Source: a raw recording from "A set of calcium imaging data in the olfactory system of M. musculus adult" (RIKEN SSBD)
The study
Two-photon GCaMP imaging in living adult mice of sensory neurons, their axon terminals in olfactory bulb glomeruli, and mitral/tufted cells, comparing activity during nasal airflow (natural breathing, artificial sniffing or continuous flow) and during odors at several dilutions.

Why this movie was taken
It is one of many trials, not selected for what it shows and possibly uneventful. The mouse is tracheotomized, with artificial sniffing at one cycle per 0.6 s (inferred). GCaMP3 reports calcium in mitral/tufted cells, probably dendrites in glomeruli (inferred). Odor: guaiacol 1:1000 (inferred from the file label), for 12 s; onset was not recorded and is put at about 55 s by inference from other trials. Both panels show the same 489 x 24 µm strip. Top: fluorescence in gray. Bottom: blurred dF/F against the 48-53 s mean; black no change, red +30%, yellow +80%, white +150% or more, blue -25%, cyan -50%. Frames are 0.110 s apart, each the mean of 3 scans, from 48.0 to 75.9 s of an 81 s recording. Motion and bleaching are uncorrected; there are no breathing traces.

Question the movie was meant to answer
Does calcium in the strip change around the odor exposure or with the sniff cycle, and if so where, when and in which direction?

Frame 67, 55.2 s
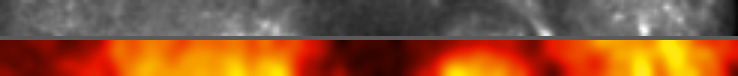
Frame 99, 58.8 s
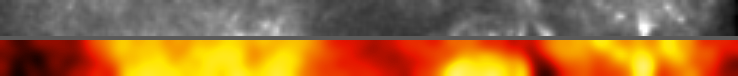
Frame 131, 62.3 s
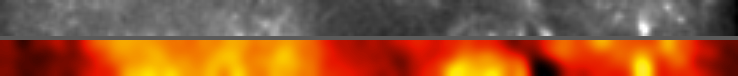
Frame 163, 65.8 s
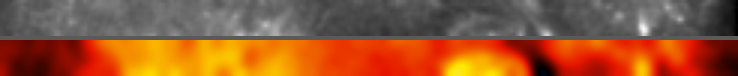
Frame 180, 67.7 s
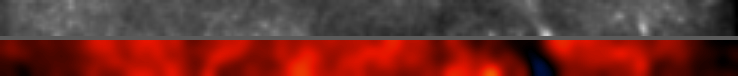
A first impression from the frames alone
A bounded territory climbs late, largely ignores the sniffs and keeps recharging with calcium for about nine seconds after the odor. Seen: this territory stays near baseline when its neighbours jump at 55.2 s, then reaches 30-45% with little sniff modulation and does not fall with them. After the inferred offset it rises to about 33% at 69.5 s, stays near 25% until 71.1 s, reaches 30% at 72.5 s and about 22% at 75.9 s, with falls to 5-10% between. Earlier notes report the late climb and persistence in three other guaiacol trials. Established: mitral/tufted tufts in a glomerulus share sensory input and can be synchronised by recurrent excitation. Inference: after odor these dendrites are driven by slow intrabulbar excitation or release from inhibition instead of by each sniff. That would be a sniff-decoupled odor after-response beside strongly sniff-locked glomeruli. Passive clearance cannot give repeated rises, and scattered light should carry the neighbours' rhythm.

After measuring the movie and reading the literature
One smell unit stays active after odor ends
In all four trials of one odor in one strip of a mouse smell center, one small patch stayed active, with slow ups and downs and no detectable sniff rhythm, for at least eight seconds after the odor response of its neighbors had collapsed; why it does so is untested.

The tests that would settle the mechanism could not be run: there is no imaging of sensory terminals, no drug, no air-only trial and no second channel. What follows concerns one territory in one strip, seen in four trials of one odor.

Most of this strip of mouse olfactory bulb follows the artificial sniff during guaiacol and settles soon afterwards. One territory about 62 um wide does not. In 4 of 4 trials it stays raised until the file ends, 8.1-8.4 s after the neighbouring broad stretch has half-fallen. After 73 s it is 27% above baseline in the main movie and 65, 65 and 46% in the others, against -4 to 7% in the broad stretch and 9-15% in the rounded patch.

The signal is real. Its halves rise and fall together, every sub-block shows it, its borders are sharp, and drift is under one pixel. Averaging three scans removes only about 5% of a sniff-rate signal. The excerpt hides when the response ends.

Several measurements went against the first reading. The rise trails the neighbours by only one frame before leak correction. Slow waves were already present before odor; relative to brightness they are clearly larger afterwards in 2 of 4 trials and about equal in the main movie and one other. Their times vary between trials. A raised tonic level carrying ongoing fluctuations is therefore a safer description than 'recharging'.

Sniff coupling is undetectable in the territory after odor in 4 of 4 trials, while three other regions keep it in 4 of 4. Pooling trials gives 0.006 against a 95% noise limit of 0.023; before odor it was 0.037. Because scattered light could explain much of the earlier ripple, a true loss of coupling is not proved.

The best account is an odor-started persistent state of mitral/tufted dendrites in one glomerulus. That is inferred. Slow glutamate input to this glomerulus is a serious rival, since tonic respiration-independent signals are published. Release from inhibition is another: one leak correction makes the territory rise at odor offset in 4 of 4 trials, the other in 2 of 4.

The kind is known. The nearest opened paper reports long odor-triggered mitral bursts that outlast the odor, in single, mutually asynchronous and respiration-entrained cells. Odor information also persists for seconds in glomerular activity. What may be new is a whole territory co-varying without a detectable sniff rhythm beside locked neighbours. The source paper and the two works with the closest titles were not readable, so that is provisional.

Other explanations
1. Slow or persistent sensory/glutamate input to this glomerulus alone, including lingering odor: 20%. For: tonic, respiration-independent glutamate signals and slow returns after odor are published for single glomeruli, and mitral/tufted calcium mostly follows glutamate. Against: lingering odor drawn by sniffs might be expected to carry the sniff rhythm, and clearance alone does not give rises.
2. Release from inhibition when neighbours stop (OFF response): 18%. For: with the leak fitted before odor, the corrected gap signal rises across offset in 4 of 4 trials (late odor to 67.7-69.5 s: 0.27 to 0.37, 0.06 to 0.52, 0.45 to 0.56, 0.45 to 0.59). Against: with the leak fitted during odor it rises in only 2 of 4, and the uncorrected trace has no step up. The pre-odor fit may overcorrect, because it counts any sniff rhythm of the gap's own as leak.
3. Spontaneous slow activity unrelated to odor: 3%. For: slow waves before odor. Against: raised level with odor in 4 of 4.
4. Scattered light, motion, focus or gain as the post-odor signal: 2%. Against: neighbours are near baseline and do not share the waves; drift is small. Scatter probably explains much of the gap's sniff ripple and first fast rise during odor.
5. Other cells or out-of-focus structure in this territory, such as juxtaglomerular cells: 2%. Cell identity comes from metadata only.

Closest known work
Nearest opened: PMC4254087, anesthetized rat mitral cells; brief odor often triggers long bursts that outlast it, with variable duration. Same: erratic odor-started persistent activity. Differs: single-unit spikes, bursts typically over 100 s, strong respiratory entrainment within bursts, adjacent cells asynchronous. Left as new: a whole territory co-varying, without a detectable sniff rhythm, beside neighbours that keep theirs, seen in one territory.
PMC8059884 (opened): glutamate onto mouse mitral/tufted dendrites; tonic, respiration-independent signals in some glomeruli beside coupled ones, and slow returns after odor. Differs: the uncoupled examples read are in awake mice during odor.
PMC13066794 (opened): mitral/tufted glomerular imaging; odor-specific activity for seconds after odor, ascribed to release from inhibition. Differs: ON and OFF ensembles largely distinct and anticorrelated.
PMC6597857 (opened): artificial inhalation; mitral responses can outlast any sensory input, often beyond 4 s; drive unclear. Differs: single inhalations.
PMC3578271 (opened): transient OFF responses in single juxtaglomerular neurons.
PMC3610170 (opened): offset responses in awake mice can follow sniff bursts; a fixed artificial sniff makes that unlikely here.
PMC7378796 (opened): robust sniff locking of output neurons; no persistent case in the passages read.
PMC4585128 (opened): no matching passage.
Not open: PMC3761593, listed as Patterson et al. 2013, odor afterimage; Matsumoto et al. 2009, odor-induced persistent discharge, seen only in a reference list. Their titles suggest the general phenomenon is established.

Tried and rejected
Scatter as the whole post-odor signal: rejected.
Drift, saturation, repeated frames, laser gain: rejected.
Excerpting, averaging and projection: the 3-scan mean keeps 94.5% of a 1.67 Hz signal, so it cannot hide the sniff rhythm, and the rhythm is seen in neighbours processed identically. Spatial averaging did not create the signal: 6 of 6 sub-blocks show it in every trial. The excerpt starts at 48 s and ends at 75.9 s, so the end of the response and long pre-odor behaviour are unseen. The unknown offset alters amplitudes and the scaled comparison of waves.
Stereotyped wave timing: not found.
Waves being new after odor: not supported; enhanced beyond level in 2 of 4 only.
Clearly late onset: weak.
Proof that sniff coupling is lost: not reached. Scatter predicts a post-odor ripple of 0.012-0.023 (odor-time or pre-odor gap/broad ratio applied to the post-odor broad amplitude), no larger than the 0.023 detection limit.
My earlier statements of 'at least nine seconds' and 'OFF response 8%' are withdrawn after a check.

